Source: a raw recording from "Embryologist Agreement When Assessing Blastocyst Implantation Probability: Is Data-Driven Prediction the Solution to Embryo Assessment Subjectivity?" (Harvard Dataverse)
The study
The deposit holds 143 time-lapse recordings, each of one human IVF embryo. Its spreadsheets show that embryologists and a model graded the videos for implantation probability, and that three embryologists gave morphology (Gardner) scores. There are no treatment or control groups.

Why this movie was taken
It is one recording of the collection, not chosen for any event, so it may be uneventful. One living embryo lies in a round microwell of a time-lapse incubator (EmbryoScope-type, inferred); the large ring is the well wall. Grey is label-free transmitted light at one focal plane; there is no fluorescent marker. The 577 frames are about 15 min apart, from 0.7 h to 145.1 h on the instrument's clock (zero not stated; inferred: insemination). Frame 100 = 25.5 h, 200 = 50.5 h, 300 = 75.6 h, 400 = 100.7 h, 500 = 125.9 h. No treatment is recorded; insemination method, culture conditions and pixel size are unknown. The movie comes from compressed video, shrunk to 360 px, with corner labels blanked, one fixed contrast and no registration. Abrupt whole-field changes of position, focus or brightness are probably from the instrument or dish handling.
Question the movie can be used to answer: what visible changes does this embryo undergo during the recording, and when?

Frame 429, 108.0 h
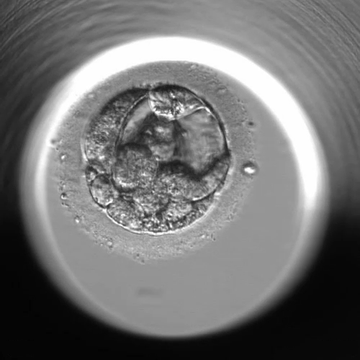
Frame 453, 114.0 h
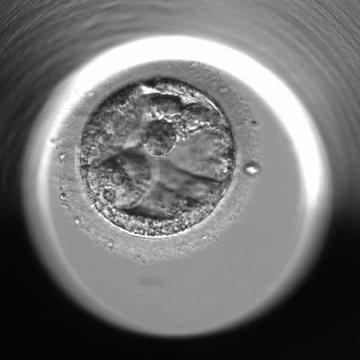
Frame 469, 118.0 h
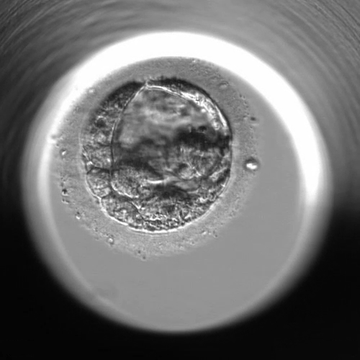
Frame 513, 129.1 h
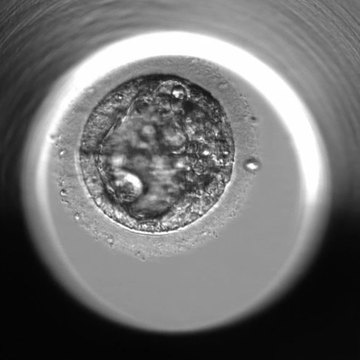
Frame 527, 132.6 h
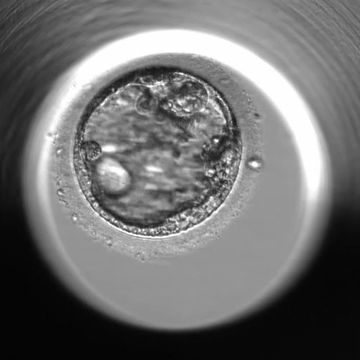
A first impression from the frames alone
Repeated pressure cycles whose late peaks reach nearly the same zona width. The blastocyst empties at least eight times (low points near 106.7, 110.3, 116.3, 123.5, 127.6, 134, 141 and 144.4 h), often within one or two sampled intervals, and major refills take one to several hours. From the notes, the zona was about 10% wider than at 108 h before the 116 h loss, and about 15% wider at each of the last three peaks. A repeated ceiling suggests a relaxation oscillator, in which pumping loads the wall until its seal or contractility gives way at a critical tension. The ceiling may have risen as the epithelium matured. Critical-tension leakage is known from mammalian blastocysts; its operation here is inference. The early collapses began at much smaller widths, so tension cannot be the only trigger.

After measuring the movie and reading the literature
Embryo repeatedly collapses, but without a fixed ceiling
This human embryo swelled with fluid and shrank at least nine times over about 40 hours, but the size it reached before shrinking was not constant, and repeated collapse of this kind is already well known.

Most important first: the repeated ceiling does not hold. Of five peaks after 130 h, three lie at 13-17% above the early width, but the embryo also shrank at 139.6 h from 10-11%, between two of them, and at 130.6 h from 8-9%. Stretch varies with a CV of 0.30 across the five and 0.43 across all eight after 112 h. By the reader's own test, scattered peak widths, one fixed limit is refuted as stated.

What does hold is the cycling. Between about 105 and 145 h the embryo forms a fluid cavity, loses much of it and refills. Its outline and the distance between beads outside the zona agree (r 0.94-0.95), so drift, focus, compression or the tracing cannot have produced the large cycles. Nine bead-distance peaks are resolved. The fastest loss exceeds the fastest refill in 8 of 9, at least twofold in 6 of 9; the 130.6 h event goes the other way. Small changes at 120-128 h are not resolved, and 15-min sampling may clip peaks by up to about 2 px.

Does stretch trigger collapse? The evidence is mixed. Over eight events width predicts onset better than elapsed refill time, but over the five late ones they tie. Before 128 h collapses began at 4-9%, and at 110 h at almost no stretch. Defining onsets as peaks favours width. Random draws match the likeness of the three chosen peaks in 37% of cases.

In the three other embryos opened, all shrink and refill and none shows a repeated limit, though each has only one or two drops. BWMX drops from 178 and then 190 px over a 150 px baseline and later reaches 200 px. OVVS shrinks early at small widths, then reaches 205 px. EQWJ reaches about 1.9 times its early width before collapsing between two frames.

The best explanation is ordinary spontaneous collapse: pumping in, leak or contraction, resealing. Size changes are seen; pressure, leakage, tension and contraction are untested and cannot be tested in label-free, single-plane images. The zona's trough width also creeps upward, so equal width need not mean equal tension.

The nearest paper opened, PMC11247853, already reports multiple collapses in human blastocysts, rapid loss, re-expansion within about 3 h and this pressure-leak-reseal account; PMC6334947 counts contractions, and PMC8664257 describes rupture at a critical stretch in Hydra. The dataset record does not mention collapse; its paper could not be read. What is left is cycle-by-cycle numbers for one embryo and an open, weakly supported idea that the limit rises with age.

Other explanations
1) Relaxation oscillator with one fixed critical stretch. For: asymmetric cycles (8 of 9), larger drops from larger peaks (rho 0.88, n=8, though both rise with time), and the width-over-time fit above. Against: drops from 4-10% stretch, including 139.6 h; late stretch CV 0.30 not clearly tighter than rise-time CV 0.36 (overlapping bootstraps, n=5); three random values from the same range are as close in 37% of draws, and the closest three of five in 99% (post-hoc, uniform null). About 7%. A limit that rises with age fits better but cannot be separated from simple growth in one embryo.
2) Leaks triggered at random or by cell events (divisions, extruded cells, poor trophectoderm). For: early collapses at almost no stretch; many excluded cells under the zona. Against: more late onsets at high stretch. Overlaps with the best explanation.
3) Active contraction of the wall: not distinguishable without a force or leak marker.
4) Focus, stage or segmentation artefact. Outside beads move with the boundary, and cavity shrinkage is visible. The well drifts about 9 px, which cannot change a distance between beads. Excluded for the large events; not for the 120-128 h wiggles or the top of the trace near the bright ring.
5) Lasting stretch or softening of the zona: trough D is 183.1 px at 127.8 h, then 184.8, 184.9, 186.7, 185.5 and 188.9 px, so equal width need not mean equal tension.

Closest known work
PMC11247853 (opened), the nearest: multiple collapses of human blastocysts measured from time-lapse; area falls rapidly, most re-expand within 3 h; explained by rising hydrostatic pressure, transient loss of sealing and resealing; names excluded blastomeres as an obstacle. Same phenomenon and same proposed cycle. The passages read show no test of whether peak width repeats within one embryo.
PMC6334947 (opened): thawed human blastocysts every 5 min, area before and after contraction, number of contractions; fewer trophectoderm cells per maximum area goes with more contractions. Compares embryos, not cycles.
PMC6993166 (opened): percent contraction, largest contraction only; attributes it to weak tight junctions.
PMC6993169 (opened): twelve embryos with two collapses, one with three; cites repeated contraction in rabbit, 1929. Counts only losses above 50%, so its counts are not comparable with the nine here.
PMC10546075 (opened): meta-analysis; multiple collapses have a worse outlook.
PMC8664257 (opened): Hydra spheroids inflate, rupture at a critical stretch and repeat.
PMC6773445 (not opened, abstract): pressure feedback on inner-ear size.
Left as new: only the cycle-by-cycle numbers of one embryo.

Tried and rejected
Whole-contour area: the trace runs into the bright ring at late peaks, so the top sector was dropped and bead distance added. First bead tracker jumped to the ring; replaced by template matching. Peaks on E gave false events at 120-128 h; D used instead. Duplicate-frame concern: none identical. Width against time as predictor: width better over 8 events, tied over 5 late ones. Not run: cavity and wall area, the reader's other proposed measures; the collection beyond 4 embryos; automatic tracing of EQWJ. The data are single-plane, compressed and shrunk to 360 px at 15 min: this cannot make the large cycles, but 15-min sampling can miss the true peak by up to about 2 px (largest gain per step), and one plane cannot give volume.

